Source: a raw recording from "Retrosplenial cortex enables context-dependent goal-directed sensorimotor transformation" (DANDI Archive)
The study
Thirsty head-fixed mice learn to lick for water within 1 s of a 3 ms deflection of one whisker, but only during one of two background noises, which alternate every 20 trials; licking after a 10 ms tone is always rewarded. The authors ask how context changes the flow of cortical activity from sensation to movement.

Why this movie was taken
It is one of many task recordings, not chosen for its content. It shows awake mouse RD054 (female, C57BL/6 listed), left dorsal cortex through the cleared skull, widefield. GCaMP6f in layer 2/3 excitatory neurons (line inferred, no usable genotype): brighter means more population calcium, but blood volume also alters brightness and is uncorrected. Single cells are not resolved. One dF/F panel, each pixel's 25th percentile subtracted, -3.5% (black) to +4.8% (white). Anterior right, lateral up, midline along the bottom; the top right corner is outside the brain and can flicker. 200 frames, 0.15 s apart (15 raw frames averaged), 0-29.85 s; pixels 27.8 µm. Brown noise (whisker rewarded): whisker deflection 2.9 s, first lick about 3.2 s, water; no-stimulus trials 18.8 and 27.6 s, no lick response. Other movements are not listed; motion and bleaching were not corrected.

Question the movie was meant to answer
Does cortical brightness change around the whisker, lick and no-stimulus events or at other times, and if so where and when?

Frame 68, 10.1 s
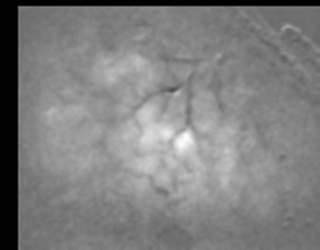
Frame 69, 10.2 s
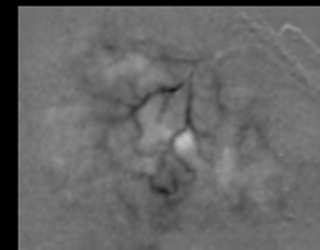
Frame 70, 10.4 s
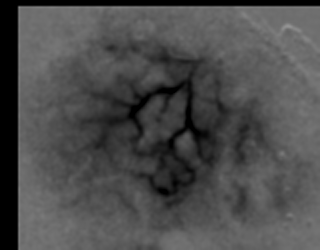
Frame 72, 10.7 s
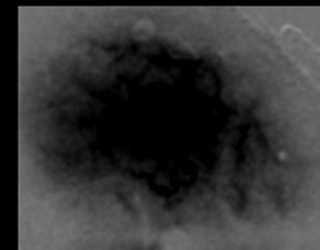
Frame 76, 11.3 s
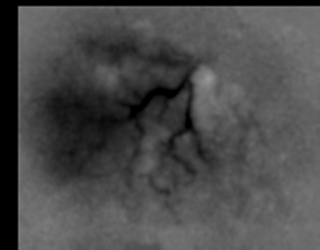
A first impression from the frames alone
Abrupt collapse of a strong sensorimotor surge, beyond what the first vascular response produced. Seen: the clipped central-medial activity of 9.2-9.8 s falls at 10.1-10.4 s. By 10.7 s the arteries and the tissue between them clip to black together, and islands between vessels re-emerge by 11.3 s. After the lick, dark vessels stayed distinct from tissue for over a second. The earlier notes put the steepest drop at about twice the fastest blood-related fall in the GFP mouse. Established: dilation darkens vessels and tissue, usually over about a second. Inference: firing may stop together across the territory, as a post-surge silent period (strong recurrent inhibition, or the trough after an unusually synchronous event, since some GCaMP6 lines have epileptiform events), with blood added. Summed hyperaemia from the 8.2 and 9.2-9.4 s surges plus settling of the brain is the main rival. Clipping hides the true depth.

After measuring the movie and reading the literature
Sudden cortex-wide darkening after a burst of activity
After a strong burst of brightness over the sensorimotor cortex of one awake mouse, the whole territory and its arteries darkened within about half a second and recovered over the next second, once in this recording; the likeliest but untested reason is that the calcium signal ended just as a wave of extra blood arrived, and nothing here shows that the neurons fell silent.

What could not be tested comes first: with one wavelength, a clipped display, unlisted movement and no field potential, calcium and blood cannot be separated. This is one event in one mouse.

The event itself is real. From 9.9 to 10.65 s the centre of the left sensorimotor cortex falls from +3.7% to the display floor, and most of the field crosses its baseline within about a quarter of a second. Of 18 territory-wide falls above 1.5% in six movies, only this one exceeds 3.1%; it is at least 4.8%. Its fastest drop, 2.7% in 0.3 s, is over three times that after the lick and 2.2 times the fastest in the single GFP movie. None of the five other movies repeats it.

Could processing have made it? Clipping makes the black look uniform (37% of the territory), and 'below baseline' is relative to a 25th percentile. Averaging 15 frames can only blur a fall, and the outside-brain corner stays flat. The excerpt shows one event, so frequency is unknown.

The likeliest reading is two processes meeting. The surge ends, so its calcium decays; the fall scales with preceding brightness, as after the lick, while GFP falls scale far less. Meanwhile arteries darken, slightly ahead of tissue and twice as fast as after the lick. With assumed decay times, calcium decay plus GFP-sized blood gives 2.1-4.1% per 0.3 s against 2.7 observed: sufficient for many, not all, assumptions.

Some measurements go against simple local hyperaemia. Trough depth is weakly related to local prior activity, and whisker motor and retrosplenial areas deepened although they had less integrated brightness than before the first trough. A shared component, vascular or neural, is needed. Tissue recovers 0.2-0.4 s before arteries, which could mean a pause and rebound. But recovery speed is ordinary across movies, and GFP tissue also darkens between arteries and returns first, although that return is a whole-field jump that may include movement.

So a cortex-wide pause in firing is possible (13%) but untested. An epileptiform event is unlikely, since published ones are brief, recurrent flashes. Negative haemodynamic contrast in uncorrected GCaMP imaging is known (PMC5003860), as are global vascular components and strong GFP signals. The sections of the source paper that I read report no such event. What is left is a striking single example of a known confound. Unclipped 100 Hz data over many surges, with reflectance or field potential, would decide.

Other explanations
1. Network pause below ongoing firing, added to blood (about 15%). FOR: speed above the 1 GFP movie; shared depth across areas; tissue returns before arteries, with a bright island at tongue/jaw S1 at 11.25 s. AGAINST: ending of the surge plus blood can reach the speed; recovery speed is ordinary; GFP tissue also darkens between arteries and returns while they stay dark. That last comparison is imperfect: the GFP return at 15.45 s is a whole-field jump of about 0.5-0.9% that may include movement. Needed test: field potential or corrected signal, unavailable.
2. Global rather than summed blood component, or movement/arousal-driven dilation (about 10% as the whole cause without a large calcium part). FOR: uneven local prediction. AGAINST: strong scaling with prior brightness and excess over GFP.
3. Brain displacement or pressure as main cause (about 4%). FOR: edge relief at 8.9-10 s. AGAINST: relaxes smoothly through the fall.
4. Epileptiform event and its trough (about 2%). The paper's GCaMP6f line is Rasgrf2-dCre x Ai148; published events are brief flashes at about 0.1-0.5 Hz, here 1 multi-second event.
5. Lamp or display artefact as cause (<1%); checks. Display clipping does exaggerate the uniform black.

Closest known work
Nearest: PMC5003860 (opened): uncorrected GCaMP widefield in an awake mouse is dominated by negative haemodynamic contrast 1.7 s after whisker-stimulus onset, and dilated vessels darken. Same kind; differs: stimulus-evoked and averaged. Left as new: only one unusually fast, deep, unaveraged example after a spontaneous surge, cause unresolved.
PMC12119086 (opened): GFP imaging, including widefield, shows strong behaviour-linked haemodynamic changes; trial averages.
PMC4922613 (opened): awake mouse haemodynamics split into local and global parts, the latter tracking pupil; intrinsic imaging, visual cortex.
PMC8802326 (opened): fidgeting drives neural and vascular signals; review.
PMC5604087 (opened): epileptiform flashes in GCaMP6 lines; brief and recurrent.
PMC8343016 (opened, keyword passages only): induced seizures in awake GCaMP6f mice; no matching trough in passages seen.
PMC7835516 (not opened, abstract only): burst suppression under isoflurane.

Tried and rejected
- Artery/tissue contrast as a blood gauge through the trough: failed for main arteries, 80-90% of pixels clip; the contrast change at 10.8-10.95 s is clipping release. First mask was empty and was redone.
- Flat contrast in one unclipped vessel as proof of silence: rejected; another unclipped segment deepens, and GFP vessels also stay flat while tissue falls.
- Trough depth from local activity: weak, R2 0.34-0.42, peripheral pixels only; the centre cannot be tested.
- Fast recovery as a neural sign: rejected, ordinary speed.
- Fall-brightness scaling as evidence for blood: withdrawn, since GFP scales weakly.
- Motion, lamp, repeated frames as main causes.

